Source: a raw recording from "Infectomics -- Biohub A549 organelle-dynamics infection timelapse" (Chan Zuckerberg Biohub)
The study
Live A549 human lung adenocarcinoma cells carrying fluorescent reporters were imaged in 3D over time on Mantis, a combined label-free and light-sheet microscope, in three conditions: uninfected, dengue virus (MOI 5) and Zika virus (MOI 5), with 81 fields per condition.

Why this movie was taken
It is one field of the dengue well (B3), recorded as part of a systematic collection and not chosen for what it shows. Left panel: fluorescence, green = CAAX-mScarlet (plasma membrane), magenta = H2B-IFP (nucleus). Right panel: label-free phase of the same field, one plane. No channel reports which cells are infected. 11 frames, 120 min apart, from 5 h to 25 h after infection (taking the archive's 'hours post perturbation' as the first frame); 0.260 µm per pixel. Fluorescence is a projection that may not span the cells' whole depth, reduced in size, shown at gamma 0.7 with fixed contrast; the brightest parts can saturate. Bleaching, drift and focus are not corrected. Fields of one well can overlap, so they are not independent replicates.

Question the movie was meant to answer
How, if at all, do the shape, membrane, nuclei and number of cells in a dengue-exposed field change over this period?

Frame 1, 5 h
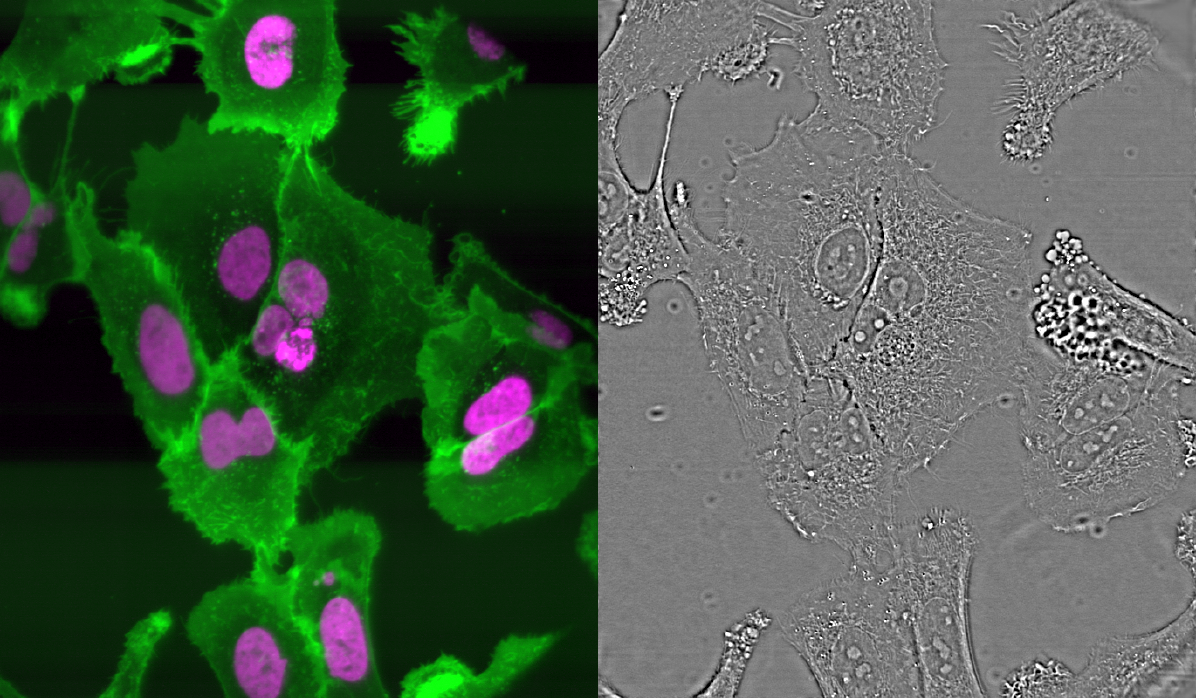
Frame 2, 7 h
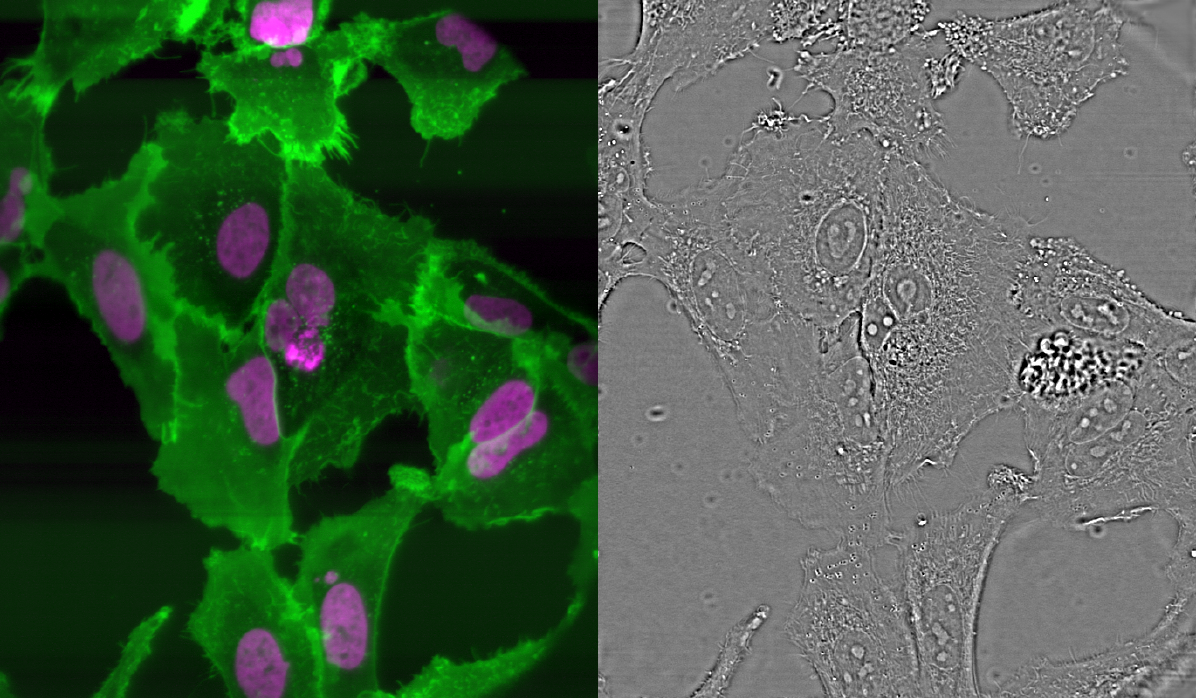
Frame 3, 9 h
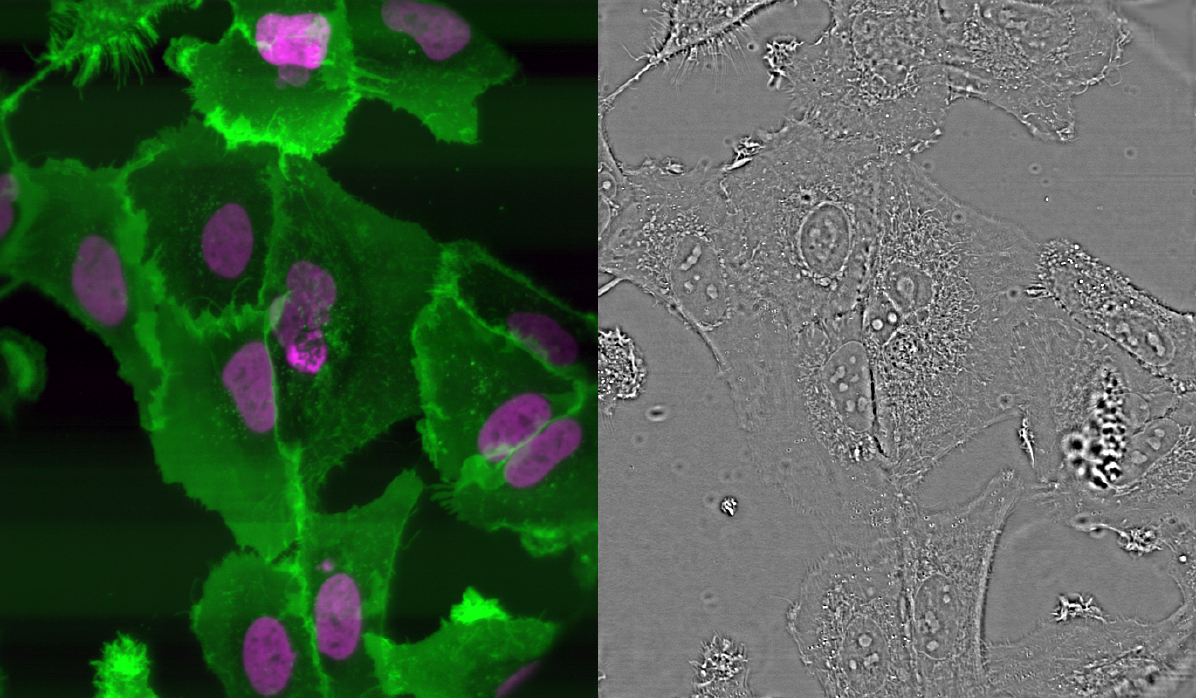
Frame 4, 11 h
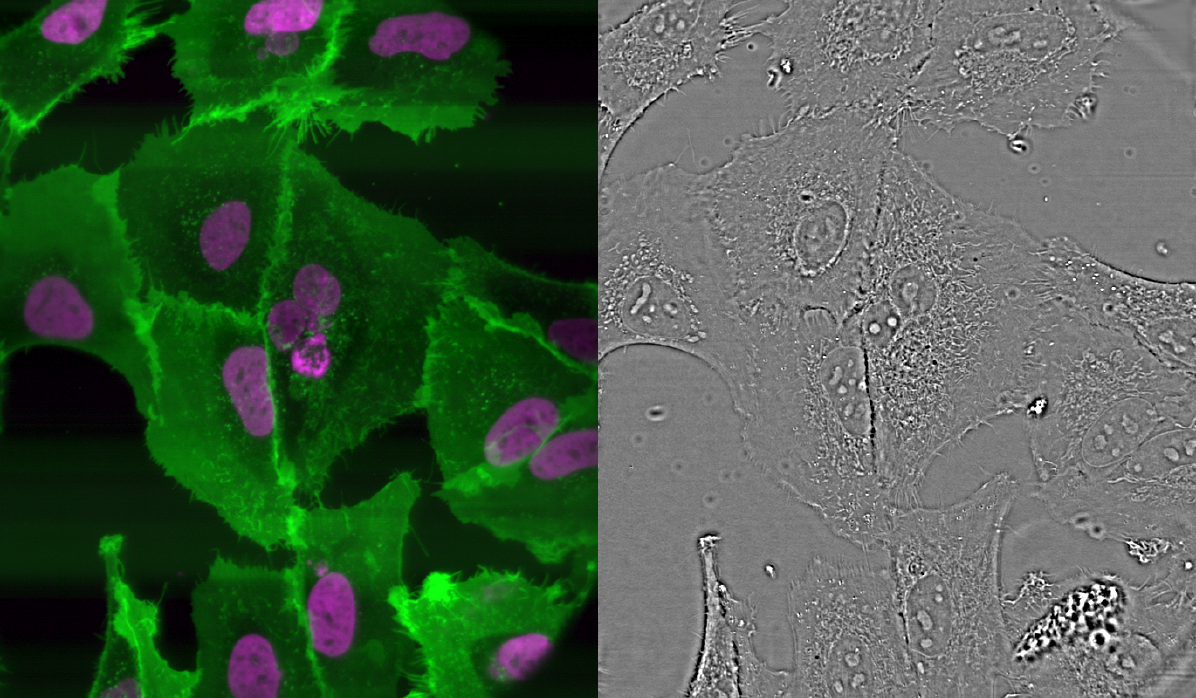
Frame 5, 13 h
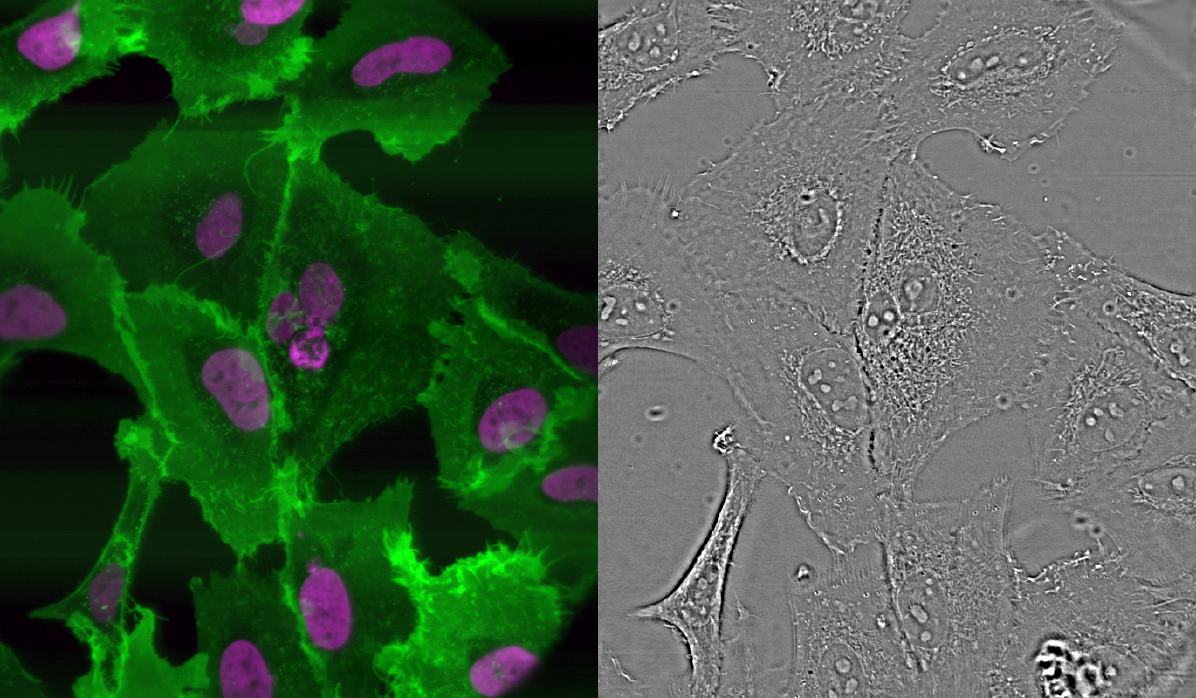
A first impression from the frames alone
A compact ring-like H2B mass persists for 20 h next to two intact nuclei without losing brightness relative to them. Seen: the mass stays a bright mesh around dark holes in every frame, and the notes measured it at a stable 2.1–2.6 times the neighbouring chromatin. Small H2B fragments lie beside it at 11–15 h, and it lies very close to the upper nucleus at 19–25 h. Established: chromatin engulfed by a phagocyte is normally degraded in lysosomes, and living nuclei add newly made histone. Inference: if this were an enclosed dead nucleus receiving no new H2B-IFP, its ratio to the living nuclei should fall through lack of supply, digestion or both. The flat ratio therefore leaves open a damaged third nucleus of the cell itself, still open to its cytoplasm, or an engulfed nucleus whose degradation is stalled. Bleaching that dominates both pools could hide the difference.

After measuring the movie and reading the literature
Condensed nucleus-like body lasts 20 hours beside living nuclei
One cell in a dengue-exposed dish carries a clump of condensed chromatin beside its two normal nuclei for at least 20 hours; over the last 16 hours it fades no faster than they do, but as those nuclei are themselves fading this does not show that the clump receives new histone, and it may be the slowly cleared remnant of a swallowed dead cell.

What is missing comes first: no 3D stack, lysosome or lamin marker, selective bleaching or known corpse as yardstick was available, so neither where the body lies in depth nor where it came from is tested. This is one object in one cell.

A large binucleate A549 cell carries a third chromatin body, a condensed H2B mesh 8-9 um across beside two smooth nuclei, in 11 of 11 frames. Its pattern matches between successive frames above all nulls in 10 of 10 pairs, and phase shows a coarse round body at the same place. Late phase graininess is not specific, since the upper nucleus is as grainy at 19-23 h.

With gamma undone, its core is 2.0-2.4 times the two nuclei with no trend from 9 to 25 h. At 5 and 7 h it is clipped, so a first fall could be hidden. The brightest tenth does drift down, 4.2 to 3.6.

A flat ratio was expected to fall if the body were sealed, on the assumption that the living nuclei are topped up. They show no net gain: both lose almost half their signal from 9 to 25 h, as the mass does, and one neighbouring nucleus falls similarly, 0.193 to 0.116. Flatness therefore cannot separate a sealed from an open body. Shared bleaching is a possible cause, not a shown one. Of 14 automatic tracks in uninfected fields, 11 fell and 3 rose (median about -0.03 per frame); only 2 fell faster than the host's nuclei (-0.065 and -0.077), and one of those had an unstable mask. Fading is thus not uniform, and dose, depth or weak histone supply in this cell may add to it. Rapid, complete digestion in this window is unlikely.

A swallowed dead nucleus is my first choice, at about 50%. CAAX signal over it exceeds the left nucleus in 10 of 11 frames, the upper nucleus in 8 and cytoplasm in 9, with bright crescents at 17 h, but ordinary endosomes could give this. A collapsed nucleus of the cell itself stays possible. Projection could make a body above or below look enclosed; it is unlikely to create the body, which phase also shows.

Long persistence is ordinary: condensed remnants in adherent MCF7 entosis can last over 24 h (PMC5624876), and H2B-GFP micronuclei are usually retained (PMC7502055). The record does not mention the structure.

I found it in 0 of 5 other movies, three uninfected. With one object, already present at 5 h, nothing ties it to dengue.

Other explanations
(a) The cell's own damaged third nucleus or a very large collapsed micronucleus: about 30%. For: nucleus-scale H2B, close apposition to the upper nucleus, extra chromatin bodies can persist. Against: stays condensed 20 h while two nuclei of the same cell stay interphase; the CAAX-bright border. The flat ratio does not favour it. (b) Debris on or under the cell: about 12%. For: only a projection and one phase plane. Against: in the phase plane of the nuclei, closely bordered by them, keeps its place for 20 h. (c) Premature or arrested mitotic chromatin in one nucleus: about 3%. For: rope-like texture. Against: 20 h beside interphase nuclei. (d) Something else: about 5%. Imaging artefact: unlikely to create an object seen in both fluorescence and phase, but clipping distorts the ratio at 5-7 h.

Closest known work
Nearest: PMC5624876 (opened), entosis in adherent A431 and MCF7; last stage with tightly condensed inner-cell chromatin, over 24 h. Same: condensed remnant in a living epithelial tumour cell for about a day. Differs: other lines, no H2B intensity ratio, no virus. What is left as new is only a single H2B-IFP brightness trace in one A549 cell. PMC7502055 (opened): HeLa H2B-GFP micronuclei mostly persist, degradation rare or never seen; small micronuclei, with etoposide. PMC2851613 (opened): HeLa H2B-GFP micronuclei stably kept up to a cell cycle, condensation varying by origin. PMC5505699 (opened): mitosis-driven entosis in adherent cells, multinucleated hosts; its inner corpse shrinks, which differs. PMC7822940 (opened): entotic and apoptotic corpses in acidified vacuoles; no long H2B trace in the passages read. PMC3485219 (opened): slower maturation of phagosomes holding an apoptotic-cell model; red-cell targets, no nucleus. PMC6721583 (opened): premature condensation in asynchronous multinucleate cells, by cytogenetic analysis. PMC6695441 (not opened): non-professional phagocytosis in normal tissue cell lines.

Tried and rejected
The watershed mask cut the upper lobe of the mass differently between frames; a fixed core disc replaced it. The texture search returned hundreds of candidates, mostly ordinary nuclei; replaced by viewing all frames. Automatic tracking gave no usable tracks in the main movie, so neighbours were followed by hand-seeded segmentation, most for only part of the movie. The dead body at the bottom was followed for one frame only, so no known corpse served as a fading yardstick. Texture stability as a test of dead, frozen chromatin failed: living-nucleus texture correlated almost as well. A search for lysosomal resistance of H2B could not be run, no searches left, so "not found" is not claimed.

